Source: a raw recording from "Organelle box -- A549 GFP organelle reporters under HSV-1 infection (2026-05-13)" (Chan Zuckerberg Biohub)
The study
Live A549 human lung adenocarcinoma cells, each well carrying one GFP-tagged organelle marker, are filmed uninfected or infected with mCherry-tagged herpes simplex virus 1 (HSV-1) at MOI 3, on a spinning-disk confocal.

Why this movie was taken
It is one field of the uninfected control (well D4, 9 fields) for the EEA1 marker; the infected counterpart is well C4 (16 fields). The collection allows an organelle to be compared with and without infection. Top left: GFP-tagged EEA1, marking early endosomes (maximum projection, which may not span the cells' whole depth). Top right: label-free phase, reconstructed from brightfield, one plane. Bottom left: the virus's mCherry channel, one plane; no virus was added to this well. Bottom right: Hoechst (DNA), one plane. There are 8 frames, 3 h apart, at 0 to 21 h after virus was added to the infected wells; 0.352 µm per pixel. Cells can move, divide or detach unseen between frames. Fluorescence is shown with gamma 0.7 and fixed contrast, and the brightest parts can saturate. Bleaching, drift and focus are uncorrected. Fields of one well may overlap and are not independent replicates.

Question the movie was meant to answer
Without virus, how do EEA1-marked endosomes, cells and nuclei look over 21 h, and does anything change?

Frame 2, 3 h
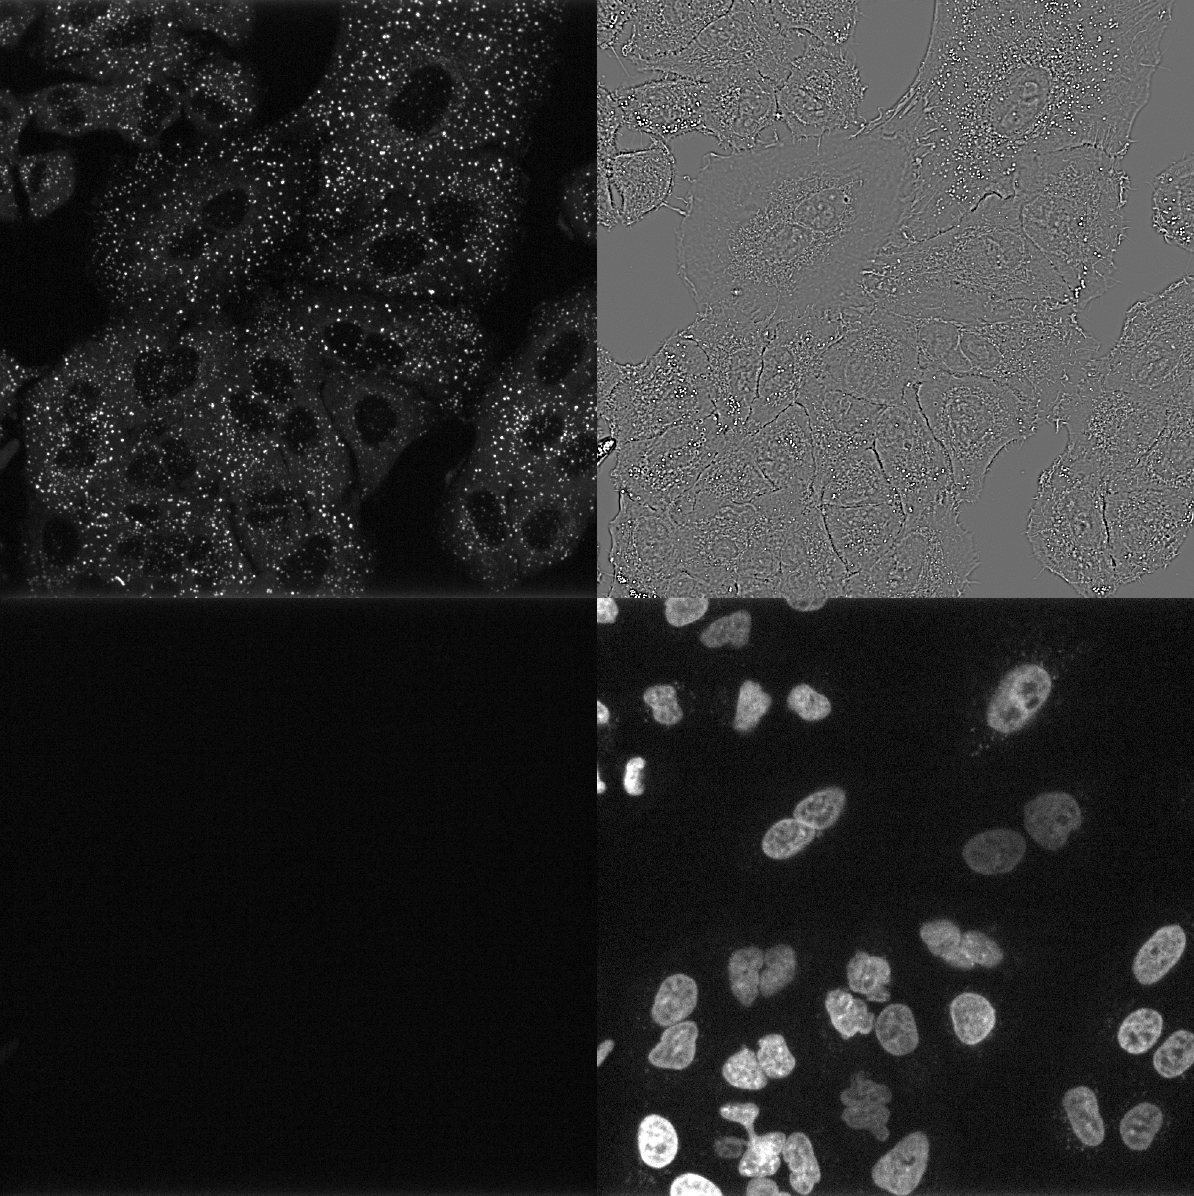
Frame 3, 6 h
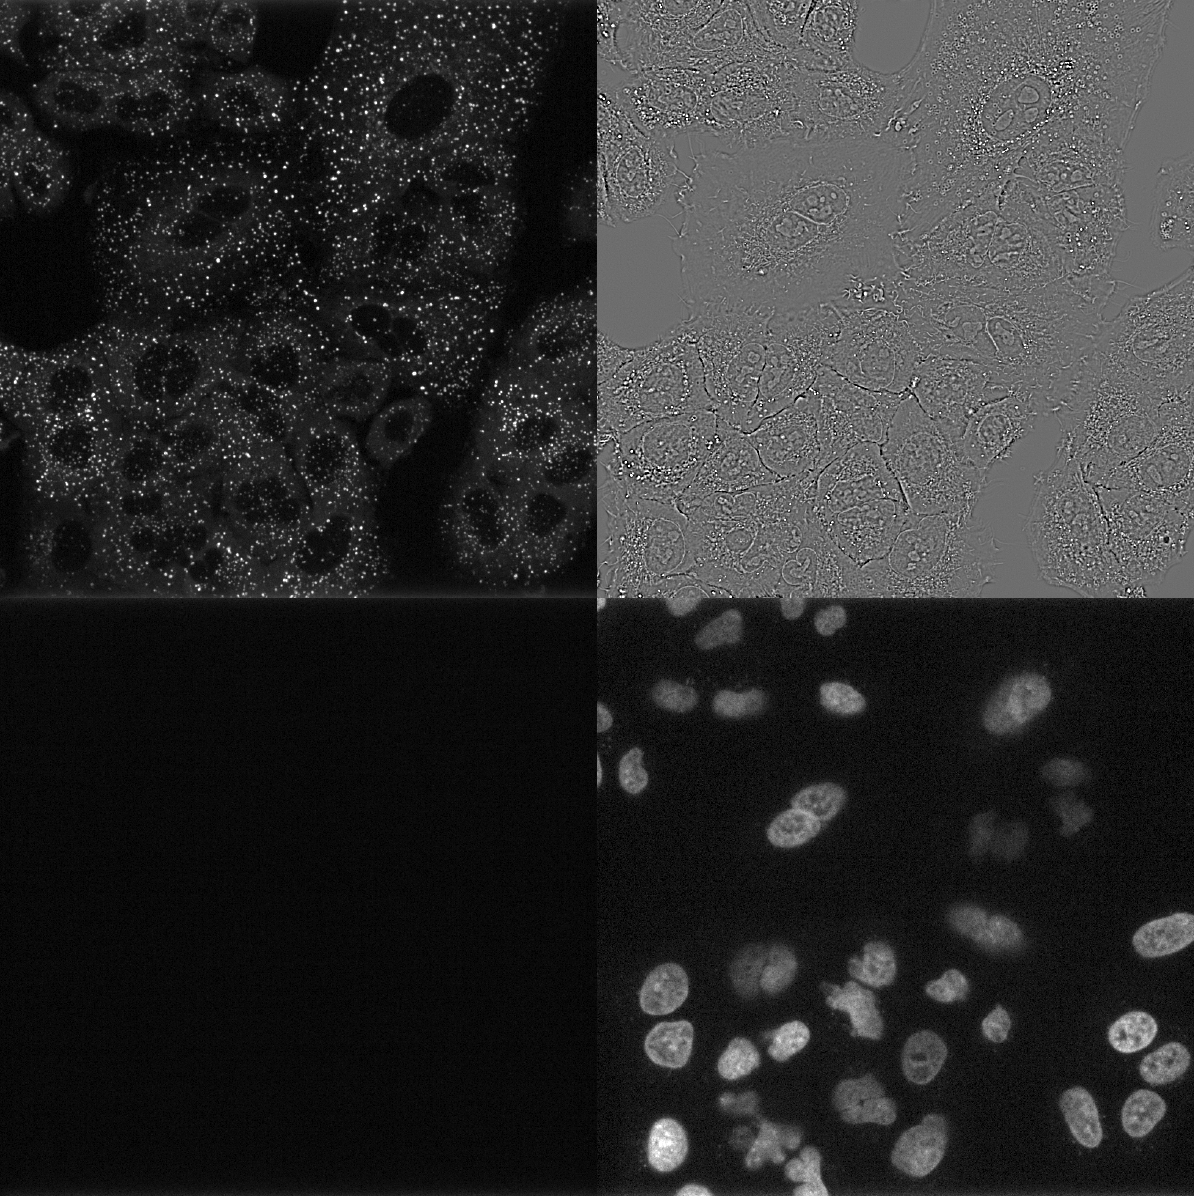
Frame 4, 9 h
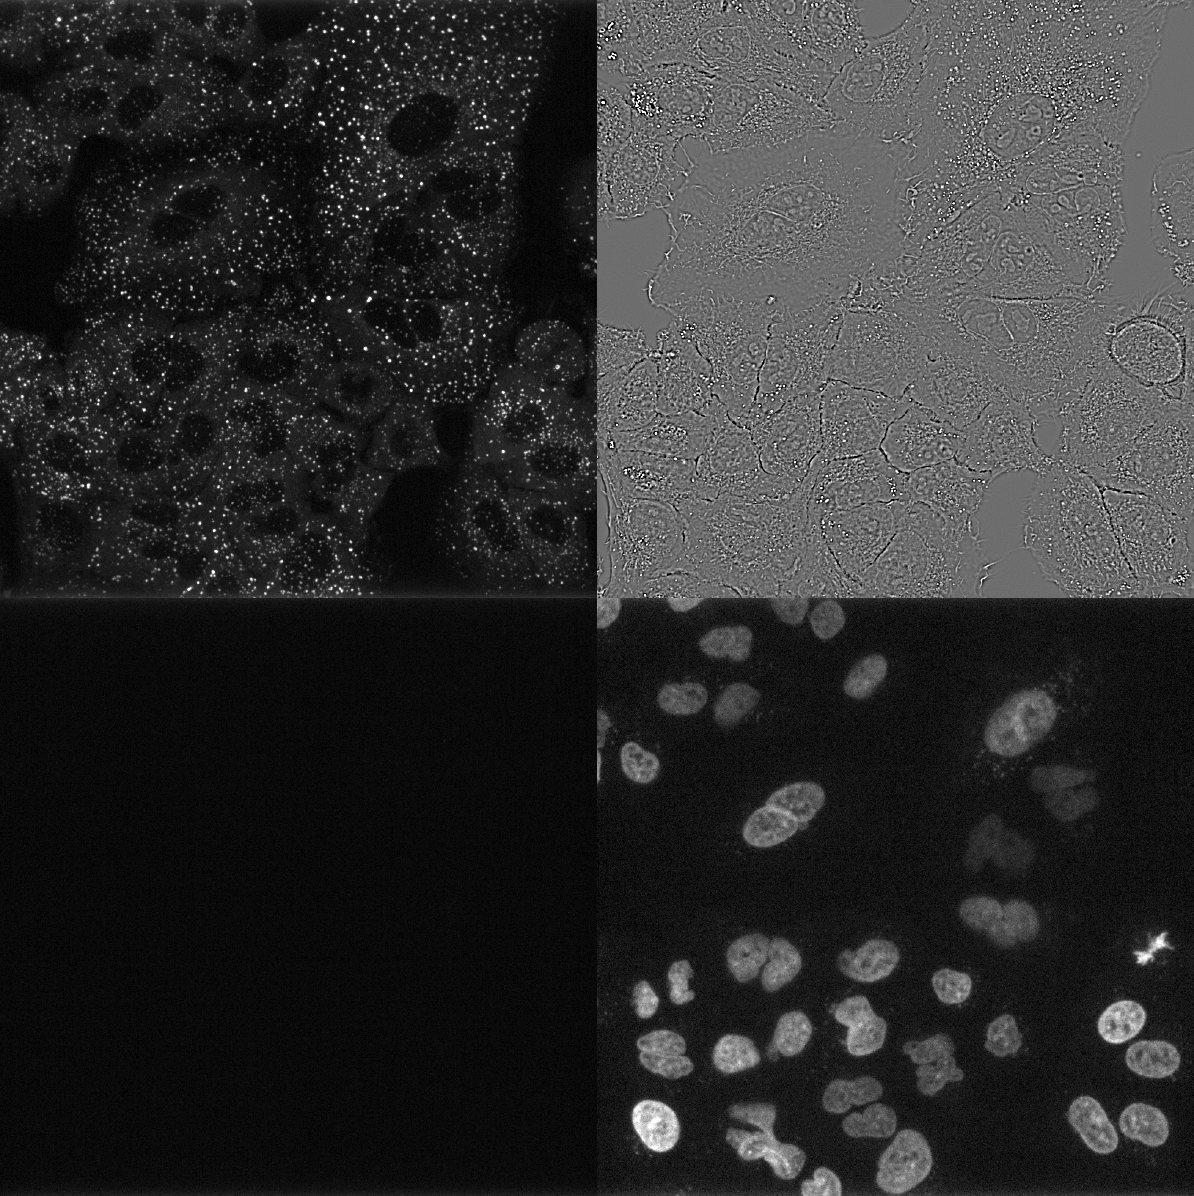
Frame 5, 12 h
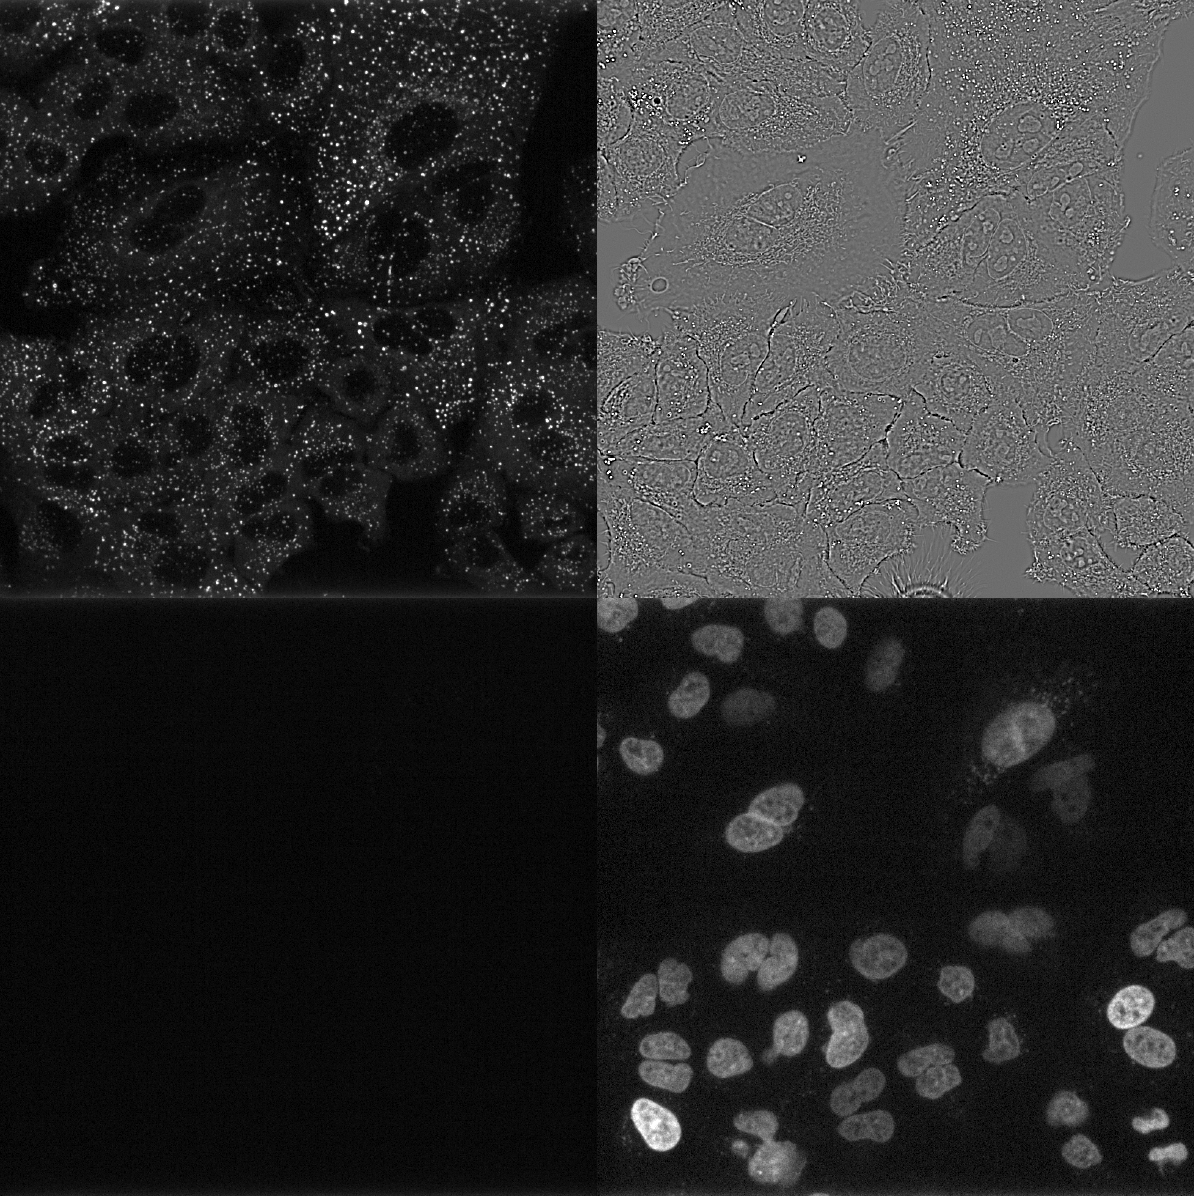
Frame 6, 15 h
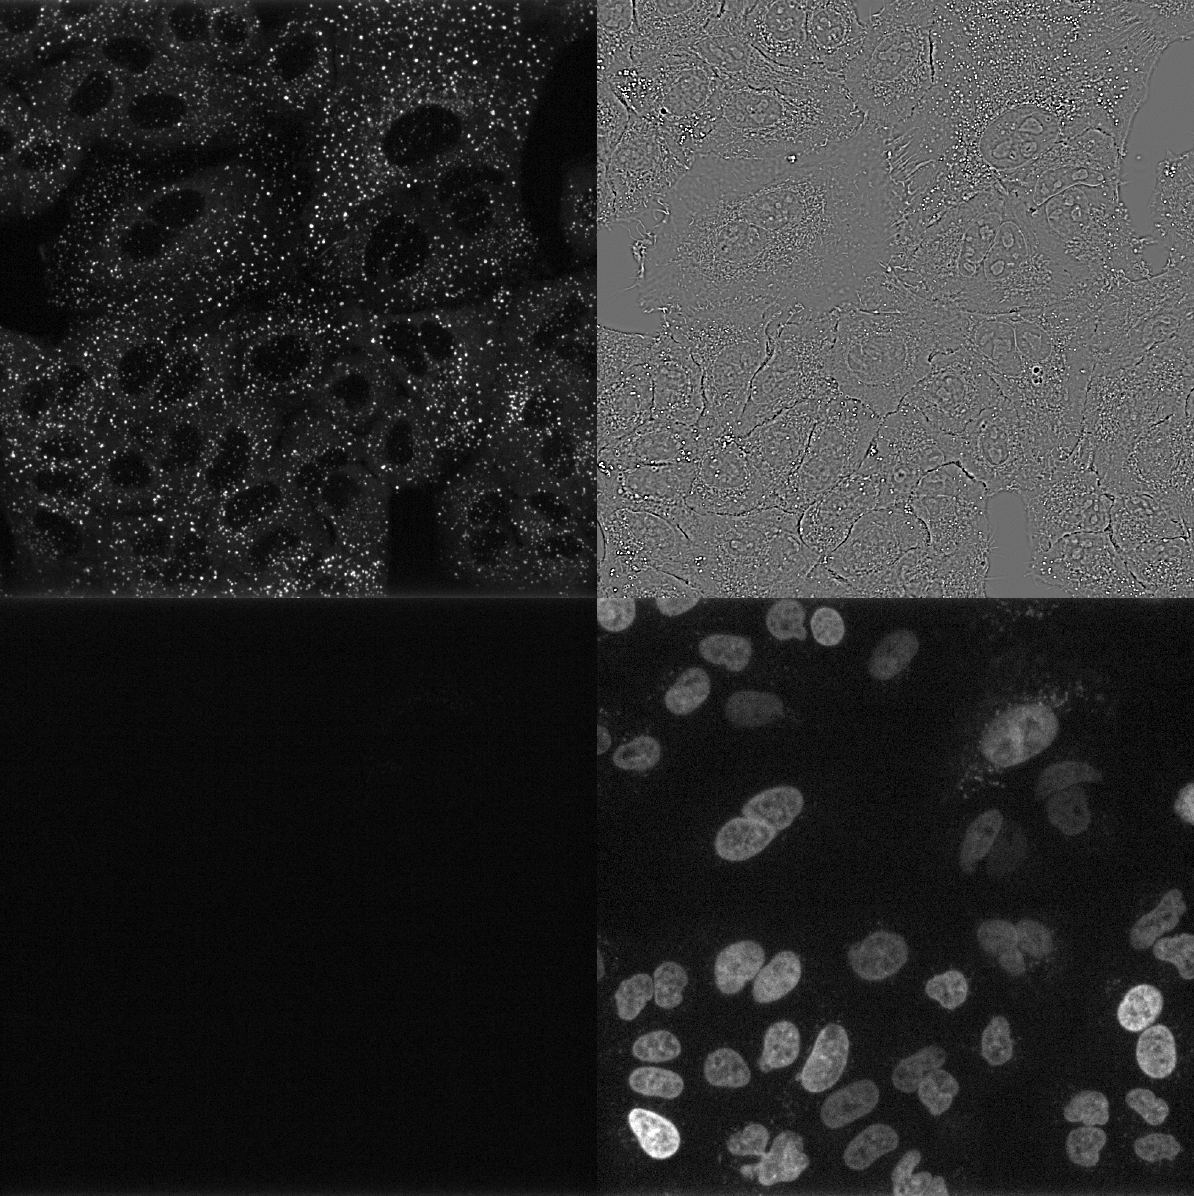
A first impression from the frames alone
Hoechst-positive cytoplasmic granules build up in one giant cell while nuclear Hoechst dims across the culture. Frames: a few specks beside the nucleus at 0-3 h become many by 12-15 h and are widespread at 21 h. They are hard to see at 6 h, when that nucleus is blurred. Nuclei generally dim over the same period, so a general gain in Hoechst signal does not explain the rise. Earlier notes record faint matching mCherry-channel signal, clearest from 12 h, although no virus is present. Knowledge: weakly basic dyes can be trapped in acidic compartments, and lipofuscin fluoresces broadly. Inference: dye-loaded lysosomes or autofluorescent residual bodies are accumulating, most strongly in a large cell that was not seen to divide and so did not dilute them. The specks could pass for weak viral signal or cytoplasmic viral DNA in the infected wells.

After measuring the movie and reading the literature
DNA dye specks build up outside nuclei
In one well of uninfected lung cancer cells stained with a DNA dye, dye-channel specks in the cytoplasm became more numerous between 0 and 21 hours in 4 of 4 fields examined while nuclei dimmed; one giant cell shows it most clearly, but what the specks are was not tested.

What cannot be settled comes first: nothing in these movies identifies the specks. There is no lysosome marker, acid-neutralising drug, unstained well or Hoechst z-stack, so the mechanism below is inference.

What is seen: Hoechst should mark nuclei, yet its channel gains cytoplasmic specks in 4 of 4 uninfected fields, all from one well (27 to 163, 30 to 147, 15 to 166 and 51 to 250 strict spots, 0 to 21 h). Counts reverse at some time points, and false (negative) peaks also rise, to 11-22. Cell-free area had no spots in the main movie and about one or a few at late times elsewhere. Median nuclear signal falls in all four fields. In the giant upper cell the count rises from 4 to 75, or net of negative peaks 2 to 42, unevenly. Its spots vanish at 6 h, when the nucleus is blurred.

The giant cell is the clearest example, not the exception. It holds 38 of 240 ring-assigned spots; 69% of 36 nuclear objects have at least three, though the looser threshold inflates that. Spot density does not follow nuclear size.

Focus is the main image-based worry, as Hoechst is one plane. In the main field nuclear sharpness matches at 0 and 21 h (0.245, 0.252), which argues against focus alone; in the other three it declined, and equal sharpness does not prove equal height. Projection is not involved.

The likeliest reading (about 55%) is ordinary: a weakly basic dye collecting in lysosomes. Hoechst protonates near physiological pH and is reported to have a 20-fold higher quantum yield at pH 4.5 (Hoechst 33258). Against a direct transfer, most nuclear loss came before 6 h while granules kept growing.

Autofluorescence probably contributes. Specks carry weak mCherry-channel signal in the giant cell (z 2.9-7.9 at 12-21 h), while nuclei show none in 24 of 24 field-frames, excluding leakage from DNA-bound Hoechst. The excess appears in 4 of 5 tested cells or regions at 12 h and 3 of 5 at 21 h, so it is not peculiar to the giant cell. Per spot it falls from 1.44 to 0.45 between 12 and 21 h, which counts against steadily maturing lipofuscin. The idea that an undivided cell fails to dilute granules could not be tested.

The record mentions none of this and no paper was found. Trapping of a basic fluorescent drug in lung cancer lysosomes and false Hoechst signals in other channels are known. The use is a caution: faint blue or red cytoplasmic specks in infected wells are not, alone, evidence of virus.

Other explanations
1. Mainly autofluorescent residual bodies, about 25%. For: mCherry-channel excess in 3 of 5 tested cells/regions at 21 h (giant 0.49, D_4_2 130,41 0.51, D_4_2 330,455 0.23) and 4 of 5 at 12 h; pooled D_4_2 z 5.5 and D_4_4 z 2.8 at 21 h. Against: no significant excess in 2 of 5 at 21 h (0.05 and 0.08; p 0.34, 0.33) despite equally bright Hoechst spots; pooled D_4_7 z 1.2; the excess per spot falls rather than grows in the giant cell.
2. Focus or plane change exposing constant granules, about 10% as sole cause. For: one plane; spots vanish in blurred frame 3; counts reverse; in the three other fields nuclear sharpness fell (0.249 to 0.230, 0.256 to 0.214, 0.235 to 0.204), so the imaged plane may have moved relative to the cells. Against: in the main field sharpness was the same at 0 and 21 h (0.245, 0.252) with 27 versus 163 spots; giant-nucleus sharpness was 0.131 and 0.126. Equal sharpness does not prove the same height. No z-series is available.
3. Mitochondrial nucleoids, about 5%. Perinuclear clumping and mCherry-channel signal argue against; resolution cannot exclude.
4. Taken-up or released DNA, or mycoplasma, about 5%. Near-absence off cells argues against mycoplasma; not excluded.
5. Bleed-through from DNA-bound Hoechst as cause of the mCherry match: excluded by 24 of 24 blank nuclear measurements. Acid-shifted dye is not excluded: PMC6392149 says shifted Hoechst can be detected to red; PMC4246133 saw the green form only at about pH 3 or below.

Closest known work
Nearest opened: PMC4246133 (passages): Hoechst 33258 protonation; states a 20-fold quantum-yield rise to pH 4.5. Same: dye chemistry that would light acidic compartments. Differs: fixed cells and solutions, no live puncta over time.
PMC7674423 (opened): Hoechst 33342 pKa and pH-dependent fluorescence, in bacteria and liposomes; no organelles.
PMC5590147 (opened): the fluorescent weak base nintedanib is trapped in lysosomes of lung cancer cells; bafilomycin abolishes its green fluorescence. Same proposed mechanism, different compound, and tested.
PMC6392149 (opened): converted Hoechst gives false signal in other channels; nuclear, laser-induced.
PMC11468280 (passages): days-long Hoechst 33342 live imaging; no match for lysosomes, vesicles or granules.
PMC6123973: no match. PMC6199859 (opened): giant A549 cells under staurosporine; no Hoechst granules in the passages read.
What is left as new: only the 21-h count of Hoechst-channel specks in live EEA1-GFP A549 cells in one well. Search covered open titles and abstracts only.

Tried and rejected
DoG >5 gave as many negative as positive peaks, so dropped. An mCherry count at DoG >6 found none even where spots are visible, so it was not a valid negative and was replaced by enrichment at Hoechst spots. GFP overlap: giant cell z 0.5-2.8 at 12-21 h, other main cells 3.2 at 21 h, D_4_4 5.0 at 12 h, most others below 2.3-3.2; GFP is a projection and Hoechst one slice, so this cannot say whether granules carry EEA1. Denser granules round larger nuclei: not supported in any of 4 fields at 21 h (rho 0.05-0.33, all p >0.08). Dilution by division: not testable (3-h spacing, one such cell). Infected versus uninfected: confounded by nuclear fragmentation.
Image handling: Hoechst and mCherry are single planes, so projection did not create the specks, but one plane can hide or reveal them. Gamma 0.7 exaggerates dim signal; amplitudes and nuclear levels were recomputed on a linear scale, spot counts were not. No averaging over time. Saturation makes 0-h nuclear levels underestimates.

